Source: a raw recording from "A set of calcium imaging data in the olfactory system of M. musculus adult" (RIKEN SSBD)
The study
In vivo two-photon GCaMP imaging of the adult mouse olfactory system, from sensory neurons to mitral/tufted (M/T) cells, comparing activity during nasal airflow and during odors at several dilutions. Most recordings are narrow strips scanned at about 28 Hz to follow single sniff cycles.

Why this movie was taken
It is one trial of a concentration series (butyric acid, 'Hex' and blank trials) in a tracheotomized mouse under artificial sniffing, one cycle per 0.6 s (inferred). Odor here: butyric acid 1:8100 (inferred from the label). GCaMP3 in M/T cells, probably dendrites in glomeruli (inferred), brightens when calcium rises. Both panels show the same 509 x 24 µm strip, 0.66 µm per pixel. Top: gray fluorescence, lightly smoothed. Bottom: dF/F against the mean of 48-53 s, 4 µm blur: black no change, red +30%, yellow +80%, white +150% or more, blue -25%, cyan -50%. 207 frames, 0.106 s apart, each the mean of 3 scans, cover 48.0-69.8 s of a 73 s recording. Odor onset is not recorded; about 55 s is an estimate from other trials of the series. No motion or bleaching correction.

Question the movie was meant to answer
Does M/T cell calcium signal change during this odor dilution, and if so where, when and in which direction, and does it follow the sniff cycle?

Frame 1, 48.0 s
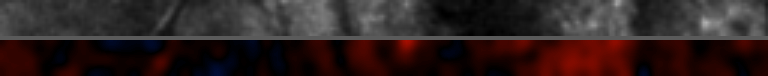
The olfactory bulb's output neurons, mitral and tufted (M/T) cells, are at rest before the estimated odor onset, but probably not silent. Each typically sends its main dendrite into one glomerulus, where axons of sensory neurons sharing one odorant receptor excite it with glutamate. Periglomerular and short-axon cells shape that input locally, while granule cells inhibit M/T cells deeper in the bulb, so an odor can either raise or suppress their firing. GCaMP3 reports the resulting calcium, smoothing fast spiking.

Here GCaMP3-bright patches of neuropil, probably glomerular dendrites, are separated by darker gaps that may be periglomerular borders or vessels. One patch about 60 µm wide, beside the broadest dark gap, sits about 13% above its own baseline mean, somewhat more in its brightest part, while most other tissue stays within a few percent of zero. Such coherent elevation suggests dendrites sharing a drive, perhaps spontaneous bursting or a response to airflow, since sensory neurons are known from other work to be mechanosensitive (PMC8007577). One frame cannot establish sniff locking.

The tracheotomy separates nasal airflow from breathing, so the artificial sniff sets when odor arrives. The test is whether very dilute butyric acid adds to, suppresses or retimes this ongoing activity.

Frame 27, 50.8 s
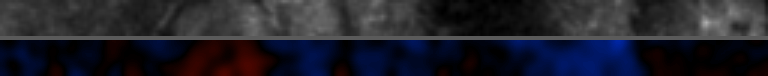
The M/T dendrites are being paced by the artificial sniff even without odor. The patch beside the broadest dark gap does not make one slow swing; its calcium peaks at 48.6, 49.2, 49.8 and 50.4 s, about 3-8% above its mean, and falls 3-9% below in between, so one beat comes every 0.6 s. The elevation at the start was simply the top of one such beat, and the 9% dip near 50.8 s is the bottom of another.

The far-end, near-end and intermediate patches beat at the same interval. This fits airflow-driven input from mechanosensitive sensory neurons, with calcium partly clearing between inhalations.

The beats are not identical across glomeruli. The near-end dendrites rise about 0.1 s before the gap-side patch, and tissue just beyond the oblique line, which barely beats, shows an isolated rise of about 10% near 50.9 s while the gap-side patch is low. Glomeruli with different drive or sniff phase would do this; a uniform brightness change would not. Such dips before odor should not be read as odor suppression.

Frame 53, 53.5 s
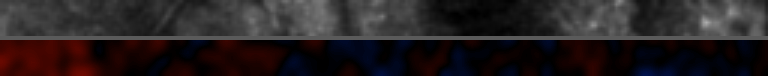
The M/T dendrites keep their resting rhythm before the estimated odor onset, one calcium beat per 0.6 s sniff in nearly every patch. The patch beside the broadest dark gap peaks at 51.0, 51.6, 52.2, 52.8 and 53.4 s, about 5-13% above its mean, and falls 4-9% below between beats. Airflow-paced excitation through mechanosensitive sensory neurons explains so regular a rhythm, which irregular spontaneous bursting would not.

The patches share the interval but not the exact phase. The near-end dendrites lead the gap-side patch by about 0.1 s, whereas the far-end dendrites peak with it or slightly later. At 53.5 s the far end is therefore at the top of its beat, about 7% up, while the gap-side patch is already falling. Different input latencies, or different mixes of mitral and tufted dendrites, which are known to lock to different sniff phases (PMC7378796), could produce this.

The rhythm sits on no sustained change, so these swings of up to about 10% are the background an odor response must exceed.

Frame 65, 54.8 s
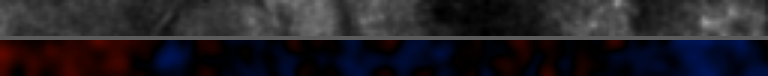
The M/T dendrites hold their airflow rhythm right up to the estimated odor onset. The patch beside the broadest dark gap dips 7-9% at 53.7 and 54.3 s and peaks at 54.0 and 54.7 s, each pair one sniff apart, continuing the beat seen since 48 s. This looks like excitation repeated with every inhalation and calcium falling in between.

The near-end dendrites peak at about 9-10% at 53.9 and 54.5 s, about 0.1 s before their gap-side neighbour, and are already rising at 54.4 s while that neighbour is still low. Because this lead repeats cycle after cycle, different input latency or cell type is a better explanation than noise, and the tissue shows no measurable sideways shift.

The far-end dendrites reach the top of their own beat last, about 10% at 54.7 s, and are still about 5% up at 54.8 s as the others fall. All these swings match earlier ones in size and timing, so none marks odor arrival.

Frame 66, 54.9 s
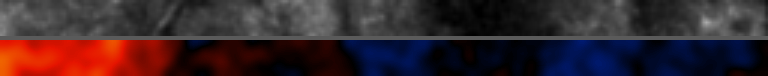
The M/T dendrites at the far end of the strip have abruptly broken out of the resting range, probably because the first odor-laden sniff has reached their glomerulus. In about 0.1 s their GCaMP3 signal climbs from roughly 5% to 33% above baseline, about three times their largest earlier swing, and raw fluorescence brightens too. They do this just when their resting beat should be at its trough. Such a fast, coherent rise suggests many dendrites excited together by a synchronous glutamate volley from sensory neurons, perhaps boosted by dendritic coupling within the glomerulus.

The strongest rise spans about 80 µm and fades near the oblique dark line roughly 105 µm in, as expected if input is confined to one glomerulus. Tissue beyond is only slightly up. The patches around the broadest gap are about 6-7% down, which is the normal low of their sniff cycle at this moment, so this is not evidence of inhibition. Movement alone fits poorly with such a broad, local increase. The timing matches the estimated onset, but a single frame cannot yet separate odor from a spontaneous burst.

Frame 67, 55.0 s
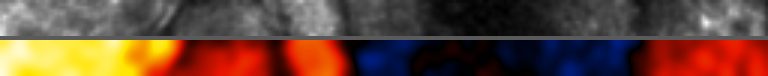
The M/T response has spread from one glomerulus to several, which strengthens the case that odor has arrived. In about 0.1 s, GCaMP3 signal in the far-end dendrites triples its rise, from about 33% to 105% above baseline. Two patches between them and the broadest dark gap climb from near rest to about 25% and 40%, and the near-end patch goes from slightly below baseline to about 25%.

The far-end patch led by one frame and is strongest. Its receptor probably binds butyric acid best, so its sensory neurons reach threshold sooner in the sniff, though weaker signals may simply emerge from noise later.

The patches flanking the gap stay about 7% down, as in earlier swings. That argues against a uniform brightness change, and the dip is still not evidence of inhibition. The far-end response now reaches about 120 µm at one edge of the strip and about 100 µm at the other, ending along the slant of the oblique process. This fits that process running at or near the border of the glomerulus. Sniff-locking of the odor response needs the next cycles.

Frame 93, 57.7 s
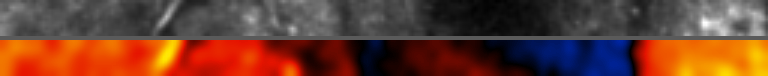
The odor-driven M/T dendrites fire once per sniff from the first inhalations, and each group declines on its own schedule. Far-end dendrites pass 150% above baseline by 55.2 s and stay there for about a second, then pulse to about 130% at 56.7 s and 90% at 57.3 s. The compact patch peaks at about 135-145% at 55.4 s, but its next sniffs give only about 75, 55 and 40%. The near-end dendrites instead build up, to 40, 75 and then 90-95% from 56.2 to 57.3 s. Differences in receptor sensitivity, sensory-neuron adaptation, or presynaptic inhibition of their axons by periglomerular cells, could separate these time courses.

Odor also retimes the rhythm: the far-end and compact dendrites peak about 0.2 s, a third of a cycle, away from their resting phase, most simply earlier. Stronger odor drive is known to shorten M/T latency (PMC4672005).

Tissue on the near-end side of the gap settles at about -9% and its beat shrinks to less than half its resting size while keeping its phase. Earlier swings returned to baseline every sniff; this does not, so it looks like inhibition holding these cells down, probably through interneurons. The drop of the responders after 57.3 s is a sniff trough within a declining response.

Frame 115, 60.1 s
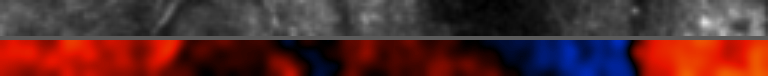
The odor-driven M/T dendrites keep pulsing with every sniff while their response decays unevenly. Near-end dendrites peak at about 87, 84, 80 and 70% above baseline at 58.0, 58.5, 59.1 and 59.7 s, with troughs near 40-50% between, and end in a trough near 35%. Their excitation is therefore declining only slowly. Far-end dendrites pulse too, but sink faster, from peaks of about 76% to 49% and troughs from 40% to 25%. Those just beyond the oblique process fall from about 30% to nearly rest, and the compact patch from about 30% to near zero between beats. Weaker receptor drive, adaptation or odor clearance could each do this.

Glomeruli take turns within the sniff. The near end peaks first, the far end and compact patch about 0.05-0.1 s later, and dendrites nearer the gap about 0.2 s later, at 58.2, 58.8, 59.3 and 60.0 s. Because this order repeats over several cycles, different input latencies are more likely than chance sampling.

The near-end side of the gap stays 7-15% down even as the excited dendrites wane, its beat still flattened. That supports sustained suppression, probably through interneurons; slow drift alone would not flatten a rhythm.

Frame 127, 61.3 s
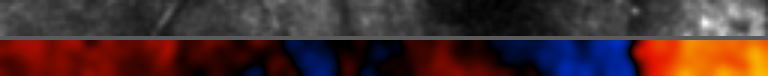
The M/T dendrites at the near end are still strongly driven and pulse once per sniff. GCaMP3 jumps from about 35% to 72-77% above baseline by 60.3 s, falls to about 31% at 60.7 s, reaches about 70% at 60.9 s and drops again to about 36-40% at 61.25 s before turning upward. Peaks and lows each repeat after one inferred sniff, which supports repeated glutamate volleys with calcium partly clearing between them.

Far-end dendrites follow about 0.1 s behind, but peak at only about 45% at 60.4 s and 38% at 61.0 s, with troughs near 20%. Their odor drive is probably adapting or losing out to inhibition. At 61.3 s the near end has begun its next rise, to about 50%, while the far end is still falling to 15%, consistent with that lag.

The neighbouring suppressed tissue stays 7-16% down. Its shallow beat reaches its low as the near end peaks and its high about 0.2 s later. That is the same phase it had before odor, only smaller and shifted down, so the persistent part is inhibition and the ripple is probably leftover airflow rhythm.

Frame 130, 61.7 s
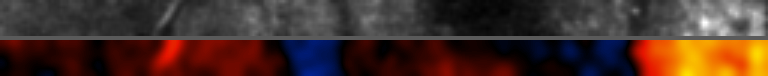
Odor drive is probably ending: the far-end M/T dendrites miss a sniff and the suppressed tissue is let go at almost the same moment. The far end, which had pulsed every 0.6 s since odor arrived, was due another beat near 61.6 s but slides on from 15% to about 5% above baseline. Within the same few tenths of a second the tissue beside the near end, held about 10% down for more than six seconds, rises from -15% to -3%. Removal of odor would stop the volleys and relieve the inhibition together; blank and other odor trials of the same strip release that tissue at nearly the same time, as expected for a fixed stimulus end.

The near-end dendrites do not stop. They climb from about 50% to 65-70% at 61.5 s and are still about 57% at 61.7 s. Their receptor may be sensitive enough to keep responding to odor lingering in the nasal mucus.

The compact patch sinks to about 10% below baseline without a beat, so it too has lost its drive, whether by adaptation, inhibition or after-hyperpolarization. The oblique process alone brightens again, to about 25%, as its neighbour beyond rises to about 13%.

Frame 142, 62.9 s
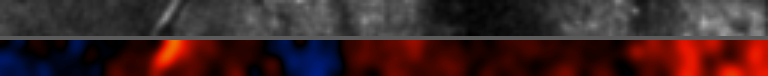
The M/T dendrites now fall into three post-odor states. The near-end dendrites still pulse, but more weakly: about 60% above baseline at 62.0 s, 46-50% at 62.6 s and 20% by 62.9 s, below their earlier troughs. Odor clearing from the mucus would weaken each volley in this way, with adaptation or inhibition possibly contributing.

Their gap-side neighbour is back on its full resting rhythm, peaking 4-10% above baseline at 61.8, 62.4 and 62.9 s and dipping about 7-10% between. The beat has regained its pre-odor size and its mean has returned to baseline within a sniff, which confirms that the earlier depression was a reversible suppression rather than drift.

The compact patch stays 7-12% down and the far-end dendrites 1-4% down, and neither shows a beat. Both had been strongly excited, so even airflow no longer drives them; sensory-neuron adaptation explains a lost rhythm well, while inhibition of the M/T cells could also do so. The oblique process pulses to about 25-38% at 61.7, 62.3 and 62.9 s. It brightens without shifting sideways, so dendritic calcium is more likely than lateral movement, though a small focal shift remains possible.

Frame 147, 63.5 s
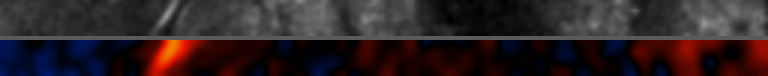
The near-end M/T dendrites are returning toward rest while still following the sniff. Their next pulse arrives on schedule at 63.2 s but reaches only about 25% above baseline, then falls to about 8% by 63.5 s. Successive peaks of about 60, 46 and 25% suggest that each sniff's glutamate volley is weakening. Odor clearance would explain this most simply, though adaptation or inhibition could contribute.

The gap-side neighbour dips about 9% at 63.3 s and returns to baseline by 63.5 s, continuing its recovered resting rhythm. The compact patch, flat and below baseline since about 61.4 s, climbs back to near zero by 63.5 s, so whatever silenced it is lifting. Far-end dendrites stay about 5% down and still show no beat.

The oblique process brightens again at 63.5 s, to about 43%, one sniff after 62.9 s. It grows while the odor responses fade, yet keeps its position, and in a blank trial of the same strip it does not brighten after the stimulus period. That favors slow, odor-dependent calcium in a dendrite paced by airflow over lateral movement, without excluding a focal shift.

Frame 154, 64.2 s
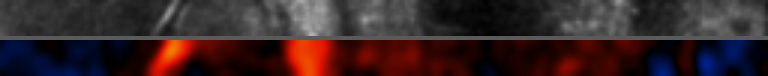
A compact group of M/T dendrites between the oblique process and the broadest gap fires a new, delayed calcium rise, just as the near-end response runs out. This is the same patch that was among the strongest responders at 55.4 s and then sat about 10% below baseline, without a beat, from about 61.5 to 63.3 s. It hovers 6-12% above baseline from 63.6 to 64.0 s, then climbs to about 20% and 33-38% in the next two frames. Its rise coincides with its resting sniff phase and with a beat of the gap-side tissue, and its raw fluorescence brightens within unchanged borders, so movement is unlikely. An adapted glomerulus regaining its responsiveness while some odor lingers could do this, as could release from inhibition or a true off-response.

The near-end dendrites manage only about 12% at 63.8 s, on schedule, then fall 3-5% below baseline, continuing the decline in pulse height. Their gap-side neighbour dips about 8% at 63.9 s and peaks at about 8% at 64.2 s, in its resting rhythm. Far-end dendrites remain about 3-5% down and still without a beat.

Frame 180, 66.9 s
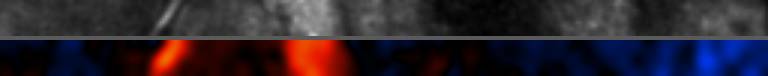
The compact group of M/T dendrites is active again and pulses with every sniff, on a raised floor, after the odor-driven cells have gone quiet. Its GCaMP3 signal peaks at about 33, 39, 46, 50 and 47% above baseline at 64.2, 65.0, 65.4, 66.0 and 66.7 s, with lows of about 19-35% between. Each inhalation thus excites it far more than at rest, and the floor rises because calcium does not clear between beats. A similar late rise appears in butyric acid trials at 1:2700 and 1:900 but not in a blank, so it follows odor and is not spontaneous. Recovery of adapted sensory input while odor lingers, release from inhibition or an off-response remain open.

Far-end dendrites regain a weak beat of their own, about 4-9% at 64.7, 65.3 and 65.9 s, after roughly three seconds without one. Two strongly driven glomeruli recovering airflow sensitivity favors fading adaptation.

The near-end dendrites sink from about 3% to 12% below baseline and nearly stop pulsing; being the last to stop, they may now be adapted in turn. Their gap-side neighbour keeps its resting beat. The oblique process also pulses with the sniff, between about 21 and 48%.

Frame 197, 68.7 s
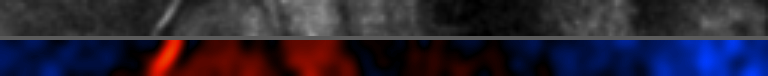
The late-active compact M/T dendrites keep pulsing with the sniff while their added drive fades. GCaMP3 peaks at about 45, 34 and 34% above baseline at 67.2, 67.8 and 68.4 s, with lows of about 21, 17 and 14%, so both the beat and the floor beneath it are falling. The beats come one sniff apart, as expected of airflow-paced excitation riding on waning late activity, and they are back near the phase this patch had before odor.

Dendrites on both sides of the broadest gap swing weakly in step in their resting rhythm. Tissue between the oblique process and the compact group instead rises about 7-10% as the compact group nears its lows. It also peaked earlier than its neighbours before odor, so this is probably its own input latency rather than movement.

Near-end dendrites stay 12-16% down with almost no pulsing. Bleaching or drift would dim them but would not abolish the beat, and in a blank trial the same dendrites keep a full beat at this time. Adaptation of their sensory neurons fits best, with lasting inhibition as the alternative.

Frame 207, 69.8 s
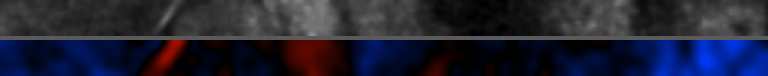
The late-active compact M/T dendrites keep pulsing with the sniff while their added activity drains away. GCaMP3 peaks near 23% above baseline at 69.0 s and 22% at 69.6 s, with a shallow low near 14-17% between, then ends near 10%. These peaks continue the earlier 0.6 s spacing, airflow-paced excitation on a fading late response.

Dendrites on both sides of the broadest gap rise about 5-12% at the same times and dip 6-8% at 69.3 s. On the near-end side, that low falls 25 inferred sniffs after its pre-odor low at 54.3 s, so the resting rhythm persists at its old phase.

The near-end dendrites stay about 16% down with almost no pulsing. Their neighbour cycles around baseline, so uniform bleaching cannot be the cause, and local drift would not remove the beat. Reduced sensory drive after strong odor exposure fits best, with lasting inhibition possible.

Overall, this trial shows mainly odor-evoked excitation, paced and retimed within the sniff, with different decay and recovery times across patches. One patch was also reversibly suppressed through the stimulus, although a blank trial shows a similar dip there, so that part cannot be credited to butyric acid alone.

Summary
Sensory neurons release glutamate onto M/T dendrites in glomeruli, while local interneurons shape the output; GCaMP3 reports the dendritic calcium, smoothed. From 48.0 to 54.8 s nearly every patch beat once per 0.6 s sniff, mostly within 10% of baseline, as airflow alone would drive it. At 54.9 s the far-end dendrites jumped to 33%, and several other patches joined at 55.0 s as odor probably arrived. The far end passed 150% by 55.2 s and the compact group about 135% by 55.4 s; both then gave smaller pulses each sniff. The near end built up to 90-95% by 56.2-57.3 s and pulsed throughout. Tissue beside the gap was held about 10% down with a flattened beat. At about 61.6 s the far end missed its pulse and this tissue recovered, probably because odor ended. Near-end pulses shrank over two more seconds. The compact group, silent from 61.5 to 63.3 s, resumed with large sniff-locked pulses to 50% at 66.0 s, then faded. By 69.8 s the near end lay about 16% below baseline with hardly a beat.

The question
Yes. M/T calcium changes clearly, mainly upward: first at the far end (54.9 s), then in several patches (55.0 s), and longest at the near end (to about 63.8 s). It follows the sniff before, during and after odor; the rhythm explains most of the variance in most patches. Odor also retimes it: far-end and compact dendrites shift by about 0.2 s and the near end by about 0.1 s, most simply earlier, while the gap-side tissue keeps its phase. A blank trial shows no such shift and no far-end response, so odor is the likely cause. Suppression beside the gap is real, sustained from about 55 to 61.6 s and reversible, but the blank shows nearly the same depression (about -9%), so residual odor or a flow change at the valve could cause it. Stimulus times are inferred from five trials of the strip. Only single trials per dilution were compared.

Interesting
First, strongly driven glomeruli went silent after odor and then recovered. The far end and compact group lost even their airflow beat near 61.5 s and regained it at about 64-65 s, the compact group with a large rebound. The rebound grew at 1:2700 and 1:900 and was absent in the blank, so it depends on odor. Fading sensory adaptation while odor lingers is my favorite, with release from inhibition possible. Imaging sensory axons while varying odor duration, then blocking GABA receptors, would separate these.

Second, the far end led by one frame in all four odor trials examined, yet faded early, while the near end peaked later and lasted longer. I am sure of the order, less of the mechanism: receptor affinity, adaptation or presynaptic inhibition. Imaging sensory axons across dilutions would show whether the timing is inherited.

Third, the gap-side tissue was suppressed here but strongly excited at 1:900. M/T glomeruli that pass from suppression to excitation with concentration are known (PMC11908152), and inhibition from better-tuned neighbours could explain it. The blank's similar dip makes this tentative; clean-line blanks and more dilutions would test it.

